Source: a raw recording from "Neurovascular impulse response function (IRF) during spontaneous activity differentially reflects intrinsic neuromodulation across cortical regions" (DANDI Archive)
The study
The authors use widefield imaging of the dorsal cortex in awake, head-fixed mice to compare spontaneous neuronal calcium, neuromodulator release (norepinephrine or acetylcholine) and haemoglobin changes, while pupil, whisking and body movement track arousal.

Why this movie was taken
It is one of many resting-state recordings, not chosen for its content, so it may be uneventful. Female Thy1-jRGECO1a mouse with GRAB-ACh; windows over both hemispheres, anterior up (possibly rotated or mirrored). Three panels show the same field: left, neuronal calcium (jRGECO1a); middle, acetylcholine (GRAB-ACh); right, total haemoglobin (blood volume; dilating vessels brighten). Grey shows change from each pixel's clip median, brighter is more; black outside is masked. No stimulus. Clip 0-54 s, 181 frames, 0.3 s apart; acetylcholine and haemoglobin are sampled every 0.6 s, with alternate frames interpolated. Pupil is mostly 22-28% of eye diameter, and 29-31% at 36-42 s. Fluorescence was corrected for haemoglobin absorption, but vessel artefacts can remain; motion and bleaching were not corrected. Smoothed; single cells are not resolved. Spatial scale not recorded.

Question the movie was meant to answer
How do spontaneous calcium, acetylcholine and blood volume vary across the cortex, and does the coupling between neuronal activity and blood volume depend on neuromodulation?

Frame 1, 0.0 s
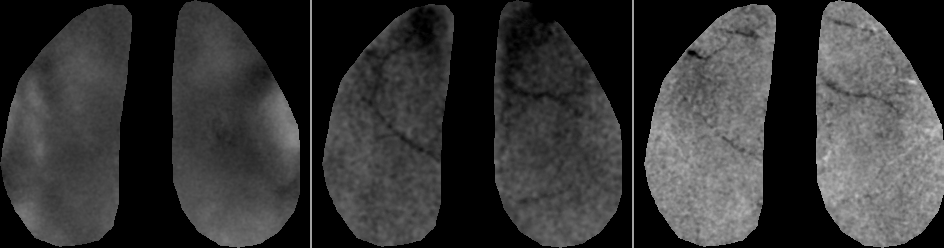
The dorsal cortex of an awake, resting mouse is being watched through three linked signals. Pyramidal neurons carrying jRGECO1a brighten as spiking, dendritic and local axonal activity raises their calcium. GRAB-ACh reports extracellular acetylcholine, supplied mainly by basal forebrain axons whose firing rises with arousal. Total haemoglobin tracks blood volume: active neurons and their partners relax arteriolar smooth muscle, so in other work blood volume follows activity by about a second or more. Acetylcholine can alter both neuronal firing and vessel tone, so the experiment asks whether it also changes that coupling.

At this moment the mouse is probably in ordinary resting wakefulness rather than drowsiness: its pupil (26% of eye diameter) is close to the recording's median of 27%, and whisking and body movement are slightly above theirs. Neuronal calcium is low over most of both hemispheres, but populations in lateral cortex are active on both sides, more strongly in one; the position suggests whisker or face somatosensory cortex, probably synchronised by callosal or shared thalamic input. Acetylcholine is below its clip median almost everywhere and lowest frontally, consistent with a momentary lull in cholinergic drive. Blood volume is nearer mid-range and fairly even, with no clear patch matching the lateral calcium, perhaps because any vascular response has yet to develop. Dark surface vessels in the haemoglobin panel could be narrowed or slightly displaced; their counterparts in GRAB-ACh are probably residual absorption or motion, not local acetylcholine loss.

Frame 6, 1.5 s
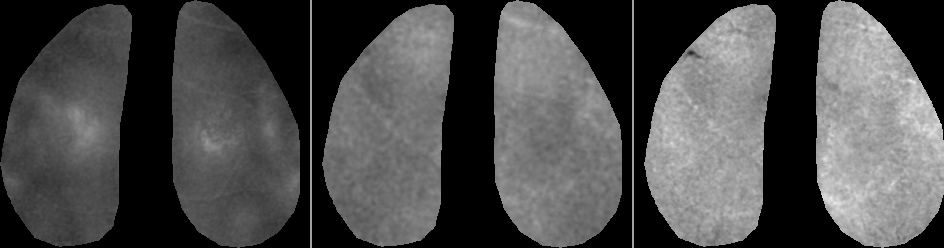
Extracellular acetylcholine appears to rise across both hemispheres: GRAB-ACh brightens steadily over 1.5 s, and frontal cortex goes from lowest to slightly highest. A burst of basal forebrain firing could do this. However, the vessel shadows fade in GRAB-ACh and haemoglobin together, so brain movement, residual absorption or a start-of-clip transient probably contributes, and the size of the rise is uncertain.

Neuronal calcium changes much faster. The lateral populations quieten within 0.3-0.6 s, posterior cortex dips briefly, and by 1.5 s matching medial patches are active in both hemispheres, probably in trunk or hindlimb somatosensory or nearby parietal cortex. Such brief bilateral patches fit spontaneous activity linked by callosal or shared thalamic input, and show no simple match to the smooth acetylcholine change.

Blood volume rises only modestly, including along the more active lateral margin. That could be a delayed response to the earlier calcium, but the rise is too diffuse to assign. The new medial patches have no clear vascular counterpart yet.

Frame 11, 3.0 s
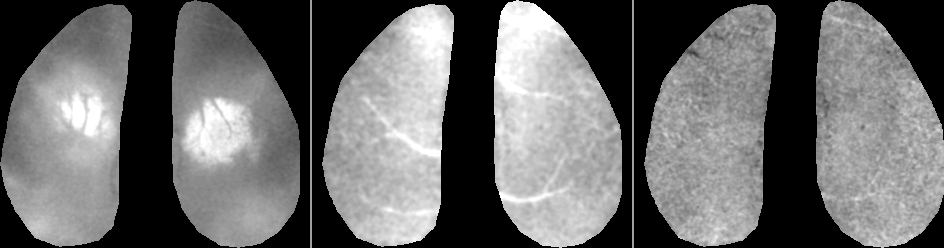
The animal probably begins to move or rouse here, engaging limb sensorimotor cortex and cholinergic axons together. Body movement over 2-4 s is above its recording median (8.4 against 5.1 mV), though a 2 s average cannot time an onset. After the medial patches fade, the cortex stays quiet until about 2.4 s. By 2.7 s, calcium surges in a sharply bounded population in one hemisphere while the matching area in the other reaches about half that level; by 3.0 s both average about 12% and activation spreads through surrounding cortex, more widely on the later side. Dark lines across both patches are overlying vessels absorbing light, not silent neurons. Calcium is sampled every 0.3 s, so one side rising sooner does not measure a conduction delay: shared drive, callosal relay and successive limb movements all remain possible.

Acetylcholine climbs across both hemispheres, most strongly frontally, strengthening the case for a genuine basal forebrain burst; in other work cholinergic axons fire sharply at movement onset (PMC10238096). Vessels now outshine tissue in GRAB-ACh, which probably reflects movement or imperfect haemoglobin correction.

Blood volume rises until about 2.4 s, then falls diffusely. Local dilation has not appeared, as expected so soon after the surge; the fall could be arousal-related constriction, waning of earlier dilation, or movement.

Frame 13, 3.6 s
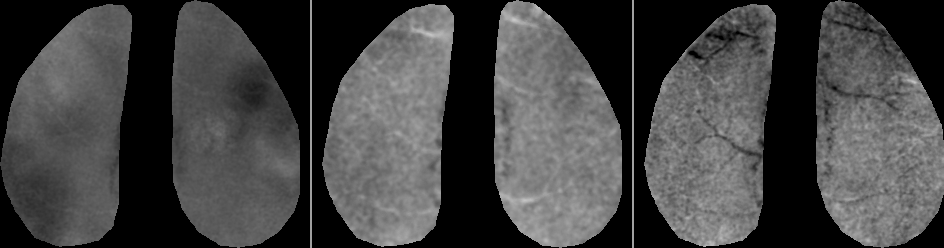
The limb sensorimotor burst ends within 0.6 s. Calcium over both limb areas falls from about 12% at 3.0 s to about 3% at 3.3 s, and only a weak remnant in one hemisphere survives at 3.6 s, so firing had probably stopped or dropped sharply around 3.0 s. Calcium also falls in the surrounding cortex, leaving low patches in anterolateral cortex on one side and posterolateral cortex on the other. These patches probably reflect a regional loss of excitatory drive or a brief inhibitory rebound.

GRAB-ACh falls just as abruptly, and the frontal excess largely disappears between samples at 3.0 and 3.6 s. Related acetylcholine sensors decay too slowly to follow rapidly repeated release (PMC10272411), and vessel contrast fades together with the tissue signal, which weakens my earlier case for a genuine basal forebrain burst.

Surface vessels darken in the haemoglobin signal, especially frontally, through constriction or brain displacement. The activated patches still show no matching dilation, but it may be too early.

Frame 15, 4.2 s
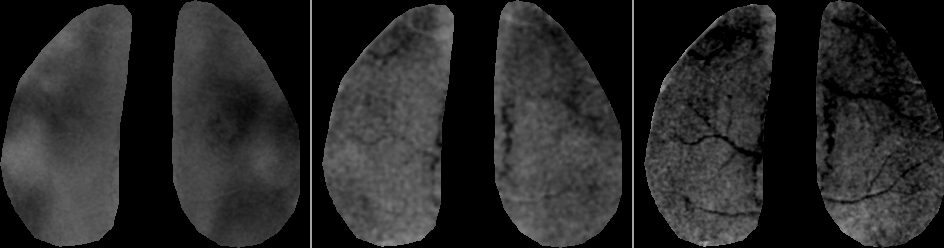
Blood volume now falls across both hemispheres, with the strongest loss in the surface vessels and frontal cortex. Whole vessels and their branches darken in place, mostly without the paired bright and dark edges that displacement would leave. This favours a real loss of blood volume, probably through arousal-related, possibly noradrenergic, constriction or waning of an earlier dilation. Sites of the recent limb sensorimotor burst show no distinct dilation after more than a second, so any local response is small, masked or still to come.

Lateral populations, probably whisker or face cortex, become active again in both hemispheres. One side peaks near 3.9 s and fades, while the other stays active, flanked by quieter cortex. Blood volume falls there too, so this activity and the global vascular change are uncoupled for now.

GRAB-ACh falls further as vessels turn dark in step with haemoglobin. Residual absorption should do the opposite, so overcorrection is likelier than I suggested earlier, and the acetylcholine fall remains uncertain.

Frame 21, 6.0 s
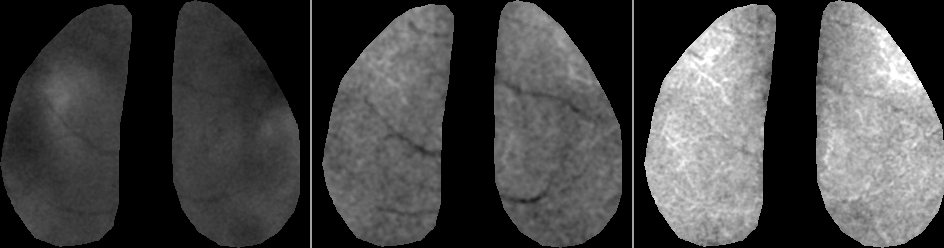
Blood volume rebounds across both hemispheres. It stays low until about 4.8 s, then climbs through 6.0 s, most strongly in anterolateral cortex, where fine surface branches, probably arterioles, brighten. This gives the first plausible local neurovascular match: calcium rose in anterolateral populations on both sides, perhaps orofacial sensorimotor cortex, at 4.5-4.8 s, about a second before those branches filled. The brain-wide rise needs a broader cause, perhaps release of the earlier constriction, dilation following accumulated activity since about 3 s, or both.

Neuronal activity keeps shifting. As the anterolateral burst ends, calcium rises broadly at 5.1 s, strongest medially in one hemisphere, then collapses to brief, mostly asymmetric patches. Residual absorption by the added blood may contribute to the overall dimming by 6.0 s.

GRAB-ACh bottoms near 4.8 s and recovers, frontally first. Its vessels stay dark after those in haemoglobin fade, so the two no longer track in step. Acetylcholine may be rising, but correction errors still prevent a firm reading.

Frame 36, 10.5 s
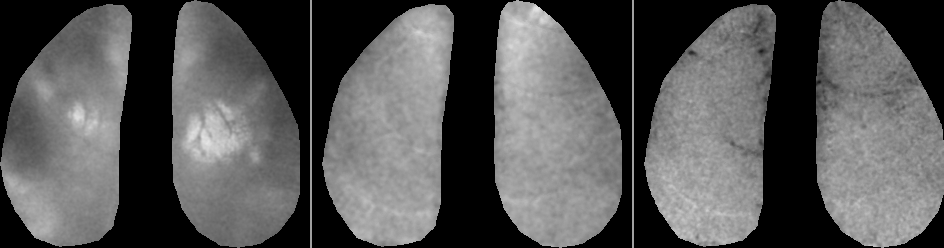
Limb sensorimotor cortex fires its second strong, sharply bounded burst, with a smaller counterpart in the other hemisphere. Two weaker events lead up to it: a one-sided patch just lateral to the limb area at 7.5 s, gone by 7.8 s, and a burst in the limb area itself at 8.7 s, sharper in the same hemisphere and gone by 9.3 s. Body movement over 8-10 s is over three times its recording median (16.6 against 5.1 mV), so repeated limb movements are likely. At 9.6 s calcium falls deeply in anterolateral cortex, overlapping the population that is strongly active by 10.5 s. Neurons there probably pass through a low-firing state before shared thalamic or movement-related drive recruits them; widespread calcium also rises, including in medial frontal cortex bilaterally.

GRAB-ACh falls frontally through 7.8 s, so the recovery suggested at 6.0 s was not sustained. It recovers frontally by 9.0 s, around the weaker limb burst, then rises across both hemispheres with the 10.5 s burst, strongest frontally as at 3.0 s. Basal forebrain drive may accompany arousal events in proportion to their strength, though interpolation blurs the order.

Blood volume drops from its 6.0-6.6 s peak, partly recovers near 9.0 s, then eases slightly. No local dilation marks the 7.5 or 8.7 s events. Vessel contrast reverses repeatedly, perhaps from breathing or movement. Mean blood volume barely changes from 9.6 to 10.5 s, so residual absorption cannot explain the broad calcium rise.

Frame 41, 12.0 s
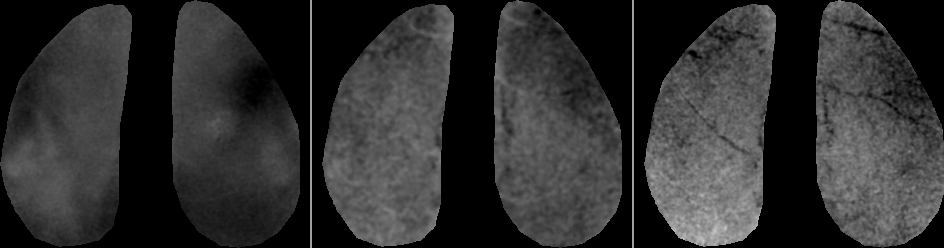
The second limb burst ends and cortex swings into a low-activity state. Calcium stays high in the larger population at 10.8 s, while its smaller counterpart is already fading; by 11.1 s only a remnant survives and both hemispheres have dimmed. Posterolateral populations, perhaps whisker or auditory cortex, then become active, by 12.0 s more strongly opposite the larger burst. By then anterolateral cortex beside that burst falls deepest. Blood volume is falling there too, so residual absorption should brighten it; reduced excitatory drive or recruited inhibition is likelier.

GRAB-ACh peaks frontally at 10.8 s, then declines through 12.0 s, repeating the sequence around 3 s. Two pairings make burst-linked cholinergic release more plausible, but the rapid fall, deepest where calcium and blood volume are also low, could still include correction error.

The vessels at the midline lose signal abruptly at 10.8 s while tissue blood volume hardly changes, which suggests displacement or venous emptying more than a cortical constriction. By 11.4 s tissue, mainly posterior, is fuller, and by 12.0 s blood volume falls most frontally. Posterior surface vessels brighten briefly, but no dilation outlines the limb patch, so a regional vascular influence probably dominates.

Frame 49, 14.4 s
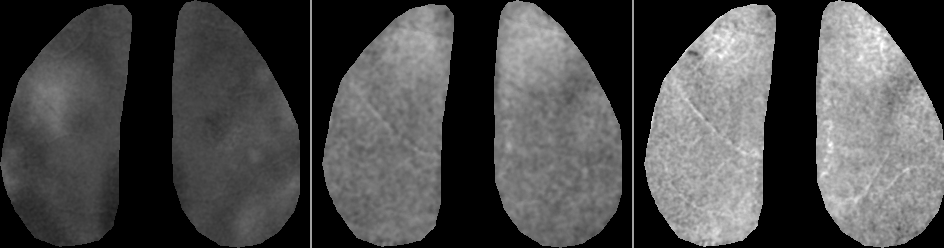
Blood volume refills across both hemispheres, most strongly frontally, where fine branches brighten. The loss lingers until about 13.2 s, then reverses quickly through 14.4 s. This rebound comes 3-4 s after the second limb burst, as the 6.0 s rebound followed the first, so arousal-linked constriction followed by dilation is plausible. Anterolateral cortex in one hemisphere refills least. Calcium there was deeply low at 12.0 s and again around 12.9-13.2 s, so reduced neuronal vasodilator drive may hold it back. However, its deficit was already more than 1 uM below the rest of cortex at 12.0 s, without the usual vascular delay, so a shared cause or a prior regional constriction is also possible.

Neuronal states change faster. Posterior cortex, probably visual and retrosplenial, falls sharply on both sides at 12.3 s and largely recovers by 12.9 s. Lateral populations then fire, followed at 14.1 s by a small medial patch in one hemisphere and an anterolateral focus in the other; only the latter persists, more diffusely.

GRAB-ACh bottoms near 13 s, then rises frontally without a strong limb burst, weakening that pairing. It shares blood volume's frontal rise, vessel reversal and anterolateral deficit, so cholinergic release and overcorrection remain inseparable.

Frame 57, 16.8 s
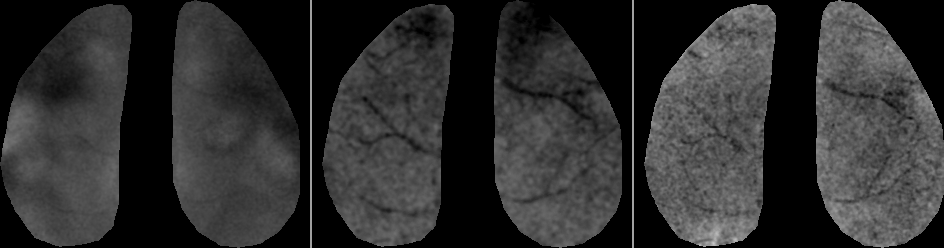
Blood volume reverses from its refilled state to a widespread loss. It peaks around 14.7-15.3 s, falls by 15.6 s, and by 16.5 s surface vessels and their branches darken in both hemispheres, most strongly anterolaterally in one, fitting constriction or waning dilation. The fall precedes the limb cortex burst at 15.9 s, so that burst cannot be its trigger, which weakens my idea that limb bursts start the vascular cycle.

Anterolateral populations, perhaps orofacial, fire bilaterally around 15.3 s before the one-sided limb burst, which has nearly gone by 16.5 s. Lateral cortex stays active as posterior calcium dips bilaterally; by 16.8 s posterior cortex recovers, while anterolateral cortex falls deeply on both sides, probably into reduced excitatory drive.

GRAB-ACh rises, then drops, with its vessels still bright after those in haemoglobin fade. Its frontal loss is deeper than the blood-volume loss, so a genuine cholinergic decline is more plausible than at 14.4 s, though the lagging vessel artefact keeps its size uncertain.

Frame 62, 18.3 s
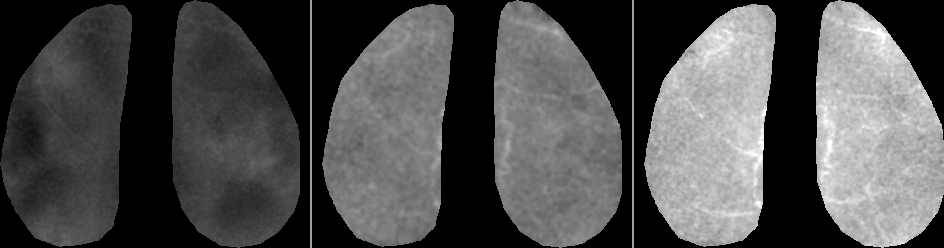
Blood volume refills across both hemispheres, climbing from 17.1 s to 18.3 s. The medial margins, near the midline draining vessels, brighten most. Surface vessels show paired dark and bright edges at 17.4-18.0 s, so brain displacement contributes, but the tissue between them brightens too, favouring a real volume rise. The refill comes about 2 s after the last limb burst rather than 3-4 s, and partial or full rebounds have recurred roughly every 3 s. An intrinsic vascular or arousal rhythm, or aliased breathing or pulse, therefore now looks likelier than burst-triggered dilation.

Anterolateral populations fire bilaterally at 17.1 s, just after their neighbours' low state, and are quiet by 17.4 s. One limb area then activates weakly around 17.7 s. By 18.3 s calcium is low widely, deepest laterally in one hemisphere and posteriorly in the other. Added blood may explain the overall dimming, but not those patches.

GRAB-ACh stays low until about 17.4 s, then rises roughly half a second behind blood volume, its vessels brightening likewise. Acetylcholine may be recovering, but delayed correction error remains equally plausible.

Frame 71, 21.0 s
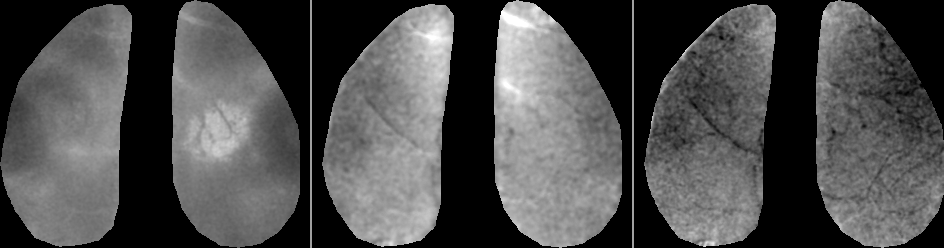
Limb sensorimotor cortex fires its third strong burst at 21.0 s, again with a frontally weighted GRAB-ACh rise. A weaker burst in the same hemisphere begins at 18.9 s, and at 19.2 s posterolateral cortex of the other hemisphere, perhaps visual or auditory, fires as strongly as the limb areas do at their peaks, covering about a quarter of that hemisphere for a single sample. Both end by 19.8 s, leaving small, matching anterolateral foci. Calcium then stays low, falling deeply in anterolateral cortex on the burst side at 20.4 s, before rising broadly with the new burst, except laterally.

Blood volume peaks near 18.6 s, then drops. Lateral tissue and fine branches lose volume first and midline vessels later, fitting arteriolar constriction followed by reduced venous filling. The fall again precedes the strong burst, and neither burst site clearly dilates.

GRAB-ACh is also raised frontally at 19.2 s, so the weaker event may carry some release too. It dips until about 20.4 s, then climbs as blood volume falls. Residual absorption could produce the overall rise, but not its excess in medial frontal cortex, where blood loss is mildest; overcorrection predicts the reverse. Genuine cholinergic release is therefore more plausible, although bright frontal vessels show that artefact persists.

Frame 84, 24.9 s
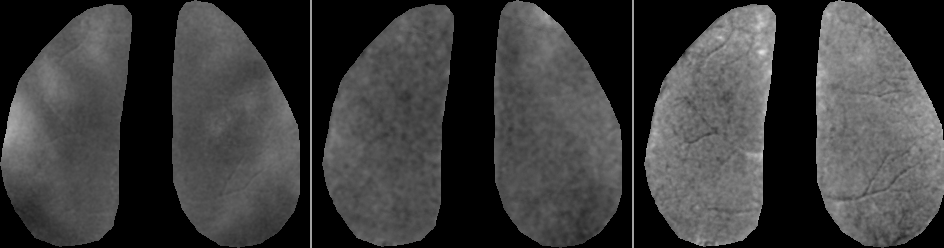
Blood volume refills from medial to lateral. The margins near the midline brighten first at 21.6 s, while lateral tissue stays depleted until about 22.8 s. By 23.7 s both hemispheres are evenly filled, then central tissue begins to lose volume by 24.9 s. Released arteriolar constriction probably drives this. The refill is too widespread to be a limb-burst response, and this peak comes about 5 s after the last, so my suggested 3 s rhythm looks too regular. Paired vessel edges at 22.2 s show that displacement contributes briefly.

The limb burst collapses by 21.6 s but flickers back in the same hemisphere at 22.2 and 23.1 s, each time for one sample and at about a third of its 21.0 s strength. Lateral populations, probably whisker cortex, are active in both hemispheres from about 23.1 s, strongest in one at 24.0-24.3 s and in the other at 24.9 s, while posterior cortex on one side dips near 24.0 s. Each side waxes separately, which points to local or sensory drive more than one common input.

GRAB-ACh drops sharply by 21.6 s, stays nearly level during the large refill, then declines again by 24.9 s with little vessel contrast. This late fall is therefore more plausibly reduced acetylcholine.

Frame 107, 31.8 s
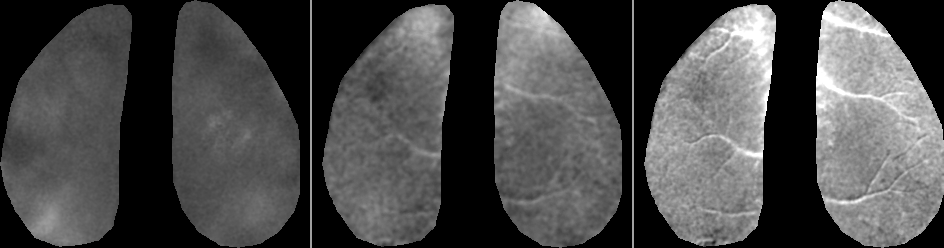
Blood collects in the large vessels draining toward the midline, which look like surface veins. The tissue loss seen at 24.9 s deepens slightly to 25.2 s, but these vessels do not empty with it. They fill strongly by 27.0 s, empty briefly at 28.8 s, refill by 29.4 s, dip again at 31.2 s and are as full at 31.8 s as at 27.0 s. Tissue rises less, and anterolateral cortex in one hemisphere lags. Passive venous filling after upstream dilation, or raised venous pressure, is therefore likely, with breathing or movement perhaps adding the fluctuation.

Neurons provide little matching drive for most of this time: lateral activity shifts between hemispheres while most cortex stays low. Limb cortex then fires a moderate burst at 31.2-31.5 s, strong in one hemisphere and weak in the other, after the vessels had first filled. By 31.8 s only faint patches of it remain, and posterior populations, probably visual, are active, more strongly in one hemisphere.

GRAB-ACh reaches a frontal low near 25.8 s, rises frontally at 29.4-30.0 s, eases, then is raised again at 31.2-31.8 s. The first rise exceeds the level at 27.0 s although blood volume is no higher, so genuine acetylcholine release without a limb burst is plausible, although GRAB-ACh vessels switching from dark to bright reveal unstable correction.

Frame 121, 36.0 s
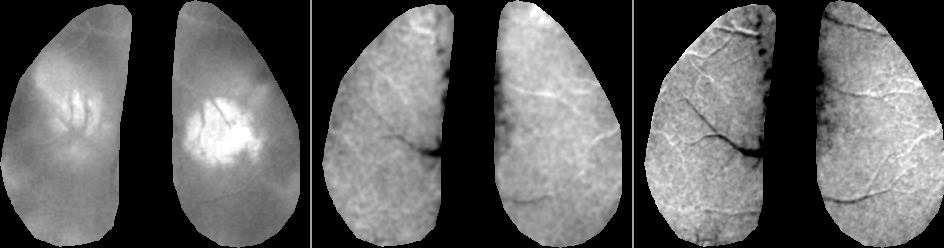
The animal is probably rousing into movement, as limb sensorimotor cortex fires a broad bilateral burst at 36.0 s, when the pupil enters its largest range; body movement over 34-36 s is about twice its recording median. An earlier bilateral burst at 32.4 s, stronger in one hemisphere, is gone by 33.3 s. Anterolateral calcium then falls deeply on one side at 34.2 s. One limb area fires briefly at 34.5 s and falls quiet by 34.8 s. The large burst starts separately in both hemispheres at 35.4 s, and by 36.0 s limb areas and surrounding cortex are recruited on both sides, about as strongly as at 3.0 s.

GRAB-ACh rises with the first burst, bottoms near 34.5 s, and is climbing frontally by 35.4 s, before the strongest activity. Pupil dilation supports real acetylcholine release, though blood volume shares this dip and recovery, so overcorrection may inflate it.

Tissue loses blood around 33.9 s before the midline vessels, again fitting upstream constriction, and refills by 35.4 s, when fine lateral branches are already bright. At 36.0 s midline vessels darken abruptly while those branches stay bright. Movement-related displacement or venous emptying is likelier than constriction, as paired vessel edges and matching GRAB-ACh defects suggest.

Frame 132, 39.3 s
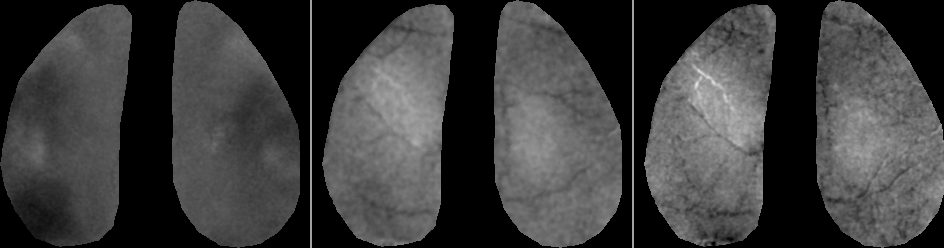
Active neurons now drive clear local dilation, the first convincing neurovascular response in this clip. Limb sensorimotor cortex stays near peak calcium on both sides from 36.3 to 37.2 s, far longer than earlier bursts. Blood volume over both areas begins to exceed its surround at 36.6 s, about a second after the burst began, and is about 1 uM above it by 37.2 s, peaking around 37.8 s, as branching vessels there brighten and frontal cortex loses blood. An adjacent larger vessel stays dark, so the bright branches are probably dilating arterioles rather than displaced veins. By 39.3 s they have faded, most in one hemisphere, leaving tissue blood volume raised around the burst sites. The 3.0 s burst peaked nearly as high but lasted under 0.6 s, so duration, and hence total activity, probably decides whether dilation outgrows the global vascular swings.

Calcium falls to about 40% of its peak by 37.8 s, surges again at 38.1-38.4 s, then by 39.0 s gives way to a widespread low with small lateral foci and a deep posterolateral trough in one hemisphere, probably through lost excitatory drive.

GRAB-ACh peaks across both hemispheres at 36.6-37.2 s, including frontally where blood volume is low, and the pupil is large, so genuine cholinergic release is likely. Its later central excess copies the dilated vessels, so overcorrection probably dominates there.

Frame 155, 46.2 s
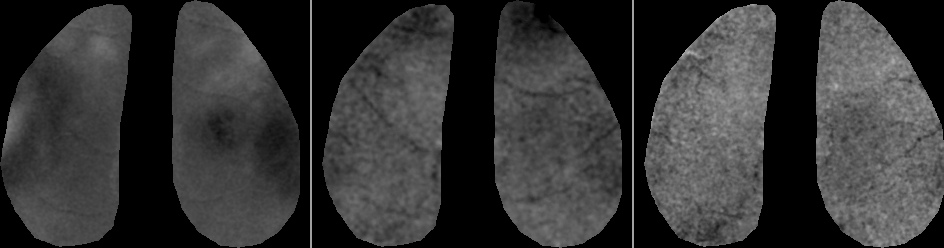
The vascular response to the large limb burst resolves. The dilated branches over limb cortex fade by about 42 s as frontal cortex refills and tissue volume evens out. Large vessels draining toward the midline then brighten at 43.2-44.4 s. That is more than 5 s after the local peak, and the same vessels filled more fully at 27.0 and 31.8 s with no local dilation, so they need not carry blood from the burst; they more simply follow the global swing, which dips at 42.6 s and recovers.

Weaker bilateral limb bursts at 39.9 and 40.5 s evoke no distinct branch dilation. At 44.1 s a brief, broad calcium rise recruits both limb areas and posterior cortex, and is gone in all but patches by 44.4 s. By 46.2 s limb cortex in one hemisphere holds a focal trough, with a deeper one lateral to it. Blood volume is reduced across the same central region, so withdrawn neuronal vasodilator drive is plausible, though the loss extends beyond the trough.

GRAB-ACh drops by 40.5 s, partly recovers at 43.8 s, then falls, most frontally. Frontal blood volume stays relatively high, so overcorrection is unlikely there; the pupil has also left its largest range, supporting waning acetylcholine, though residual absorption may add to it.

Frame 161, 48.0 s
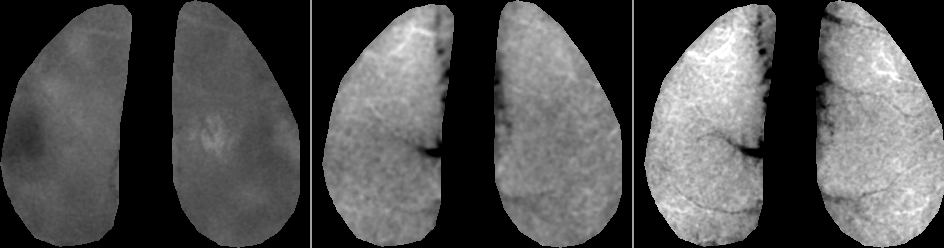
Blood refills both hemispheres, most strongly frontally, where fine branches, probably arterioles, brighten from 46.8 to 47.4 s. No strong limb burst precedes this, so arousal-linked relaxation is likelier than local neuronal drive. One central region refills late: it still lags its surround at 47.4 s, just after its calcium trough has lifted, and has nearly caught up by 48.0 s. A vascular response trailing neuronal activity by about half a second supports the reduced vasodilator drive I proposed at 46.2 s.

Vessels at the midline margins darken abruptly on both sides by 48.0 s while tissue stays full, repeating what they did at 36.0 s. Added arteriolar blood or a movement-related pressure rise may be squeezing veins empty near the sagittal sinus, or the brain may be shifting beneath its vessels; GRAB-ACh copies the defect while calcium does not.

Lateral and anterolateral populations in one hemisphere fire until 46.8 s, calcium is low by 47.1 s, and weak bilateral limb activity follows at 47.4 s, flickering back at 48.0 s, sharpest in one hemisphere.

GRAB-ACh bottoms at 46.8 s despite rising blood volume, then climbs frontally. Acetylcholine may be recovering, but the copied frontal branches and midline defects point to strong correction error by 48.0 s.

